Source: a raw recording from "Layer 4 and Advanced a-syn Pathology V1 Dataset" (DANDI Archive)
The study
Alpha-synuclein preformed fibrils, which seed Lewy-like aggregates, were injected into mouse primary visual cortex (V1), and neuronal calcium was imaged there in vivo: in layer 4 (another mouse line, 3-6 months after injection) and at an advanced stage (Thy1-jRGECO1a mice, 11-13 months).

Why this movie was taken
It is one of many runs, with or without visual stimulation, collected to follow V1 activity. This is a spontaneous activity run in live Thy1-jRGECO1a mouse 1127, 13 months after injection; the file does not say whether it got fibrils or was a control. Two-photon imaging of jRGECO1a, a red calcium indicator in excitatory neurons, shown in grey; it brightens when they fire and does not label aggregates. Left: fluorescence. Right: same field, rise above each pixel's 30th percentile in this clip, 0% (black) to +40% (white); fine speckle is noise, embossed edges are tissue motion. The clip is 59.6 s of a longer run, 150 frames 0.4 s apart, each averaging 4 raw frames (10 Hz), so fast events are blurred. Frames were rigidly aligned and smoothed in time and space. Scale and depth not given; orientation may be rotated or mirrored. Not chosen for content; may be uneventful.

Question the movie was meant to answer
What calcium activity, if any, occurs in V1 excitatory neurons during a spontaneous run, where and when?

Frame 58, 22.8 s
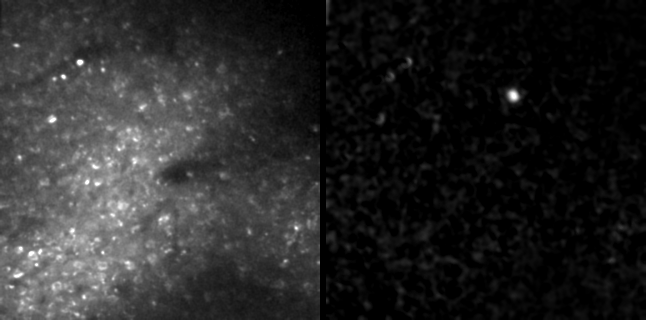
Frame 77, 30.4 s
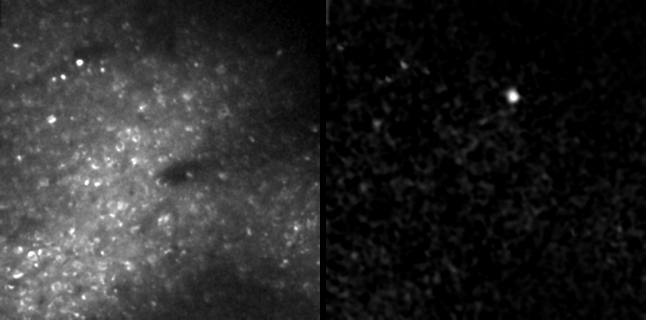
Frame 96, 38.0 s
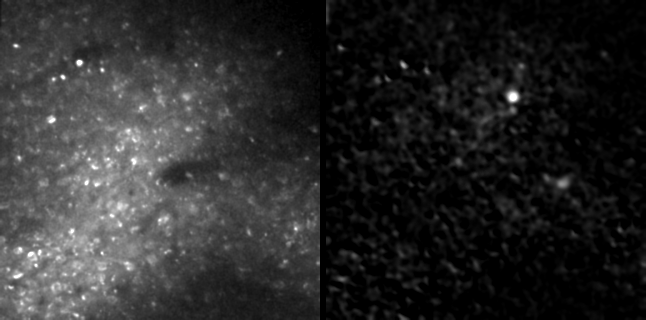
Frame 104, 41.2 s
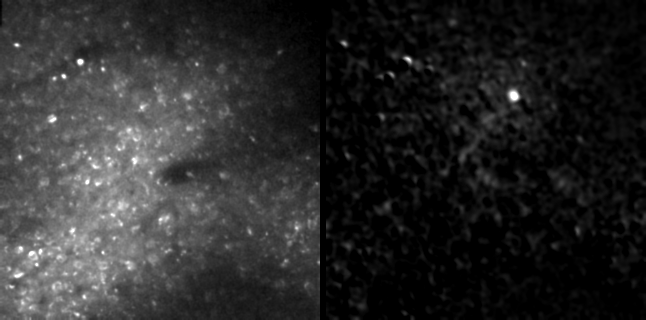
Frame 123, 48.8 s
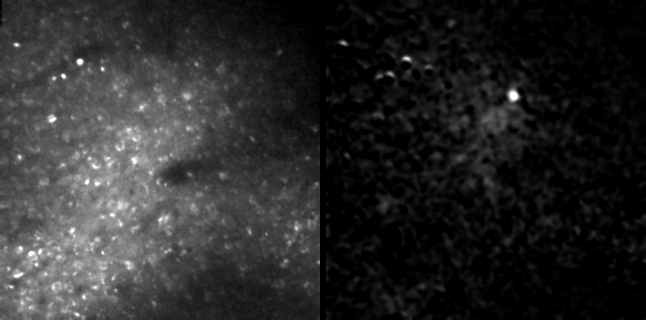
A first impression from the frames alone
A single neuron switches to a bright calcium plateau and stays there for about 39 s. Seen: the spot brightens between 19.6 and 20.4 s by about 45% in direct fluorescence. It then stays nearly level to the end of the clip, with no decay, no separate bursts and no recruited neighbour, while the bright bodies' displacement signals pass through several orientations. Established: jRGECO1a in Thy1 mice normally fades far faster, so continued calcium entry or a failed return to rest is needed. Inference: tonic or bistable firing, calcium overload in a stressed or photodamaged cell, or a non-calcium step such as a pH change in trapped indicator (this fluorophore family is pH sensitive). The movie cannot rank these or tie the event to synuclein.

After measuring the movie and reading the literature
One brain cell brightens suddenly and stays bright
In the visual cortex of a living mouse, one spot the size of a cell body brightened within about a second and stayed bright for at least the last 39 seconds of the clip, where other flashes lasted seconds; the cause cannot be told from this recording.

Most calcium signals in cortical neurons are brief; in Thy1-jRGECO1a mice the published half-decay is 110-180 ms. Here one body-sized spot, only faintly visible at first, brightens by 46% between 19.6 and about 21 s and stays up to the clip end, at least 39 s. Among the 72 largest fast rises in six movies, eight stayed up 18 s or more. Seven of those belong to two whole-field movements; this is the only one left.

What is untested comes first. There is one channel, no z-stack, no raw trace, no electrical recording, no injection group and no end to the event. Calcium, neuron identity and cause are therefore inferences.

The obvious artefacts fail. The left panel is not saturated, the spot does not slide or change size, and tissue position and focus do not change at onset. A motion-and-focus fit predicts 275 where 406 is seen. A different body in the clip rises at 37 s and decays with a time constant of 2.4 s. Frame averaging and smoothing blur the onset, so its speed is only bounded, and would hide regular spikes; they cannot create a step lasting about 98 frames. The right panel's percentile baseline does not create it either, since it is in direct fluorescence. Excerpting cuts off the ending, so 39 s is a minimum.

Several measurements qualify the reading. The further rise at 41 s is motion. The spot crept up slightly before the step. Its solid fill, which I first took as a sign of damage, is not unusual: at least four ordinary brief events look the same. A small body, a fibre-like line and a diffuse patch brighten from about 25 s. The line was drawn by eye, 18 of 4000 random lines rise as much, and focus worsens later, so its link to the spot is unproven.

One of five other movies has a weaker sustained step, in mouse 1165, with a coincident shift that recovers while the step stays. Four of five have none beyond motion.

The nearly flat level, with no more ripple than before or than similarly bright bodies, slightly favours a sustained calcium elevation from stress or failed clearance over regular firing, but a pH-like change would look the same.

The record reports nothing of this kind and I found no paper from the dataset. The nearest paper opened describes ultralong signals in cultured neurons possibly linked to dying; a fibril study found no altered transient kinetics. What remains new is one in vivo onset. It cannot be tied to synuclein.

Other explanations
1) Sustained tonic firing or a long depolarised state, about 0.35 (within a real fluorescence rise). For: calcium-like fast rise. Against: no excess ripple or separate bursts, but 0.4 s averaging plus smoothing would hide regular spikes.
2) Non-calcium fluorescence step (pH, photoswitching, release from lysosomes), about 0.15. For: jRGECO1a accumulates in lysosomes and photoswitches under blue light; flat level. Against: body-sized, single cell, no blue light recorded.
3) The rest, about 0.1 within, is cause unspecified.
Outside a real fluorescence rise (total about 0.15): a bright object or local z movement into the plane, about 0.1. Against: no shift or focus change at onset, fixed centroid, 320 other bodies barely change (median 0.968; 10-90% 0.83-1.09 at frames 53-60 against 0.84-1.12 at frames 1-10). Not excluded for a very local movement, as there is no z-stack. A non-neuronal cell, about 0.04; no approach seen. Display, splice or saturation, about 0.01.
Later fibre and patch: neurites or neuropil, or slow focus drift; cannot be separated.

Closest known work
NEAREST OPENED: PMC9699699 (passages). 'Ultralong lasting' calcium signals in cultured cortical neurons expressing GCaMP6m, possibly tied to apoptosis. Same: occasional very long signals in single neurons. Differs: culture, green viral indicator. Left as new: one abrupt onset in vivo in an aged red-indicator mouse, cause unknown.
PMC8643497 (opened at passages): striatal fibrils, GCaMP6s, awake somatosensory cortex at 9 months. Same: synuclein seeding and two-photon imaging. Differs: hyperreactivity and explicitly no change in transient kinetics; no plateau in the passages read.
PMC6181368 (opened at passages): Thy1-jRGECO1a mice, half-decay 110-180 ms, lysosomal accumulation; no long plateau in the passages read.
PMC4846379 (opened at passages): nuclear exclusion, lysosomal puncta, photoswitching; supplies rivals.
PMC3835324 (opened at passages): resting calcium in tau mice; cites calcium overload in 20% of neurites in plaque-bearing mice; no onset.
PMC11507930, PMC9736441 (search openings only, a check, not opened): death of inclusion-bearing neurons; no calcium in the openings.

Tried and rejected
Second step at 41 s as biology: rejected, coincides with a field jump. Other sustained rises, 7 of 8 in the ranked set: rejected, each group is synchronous. Solid fill as a sign of damage: rejected, at least four ordinary events are solid too (several other windows in that test were unusable, being too near the clip start or wrongly bounded). Wave along the fibre: rejected, half-times 27-31 s show no order. Extra ripple on the plateau: none. Cell two months earlier: plane match too poor. rec_16238447 as the same field: r=0.10. Raw 10 Hz trace and end of event: not available.

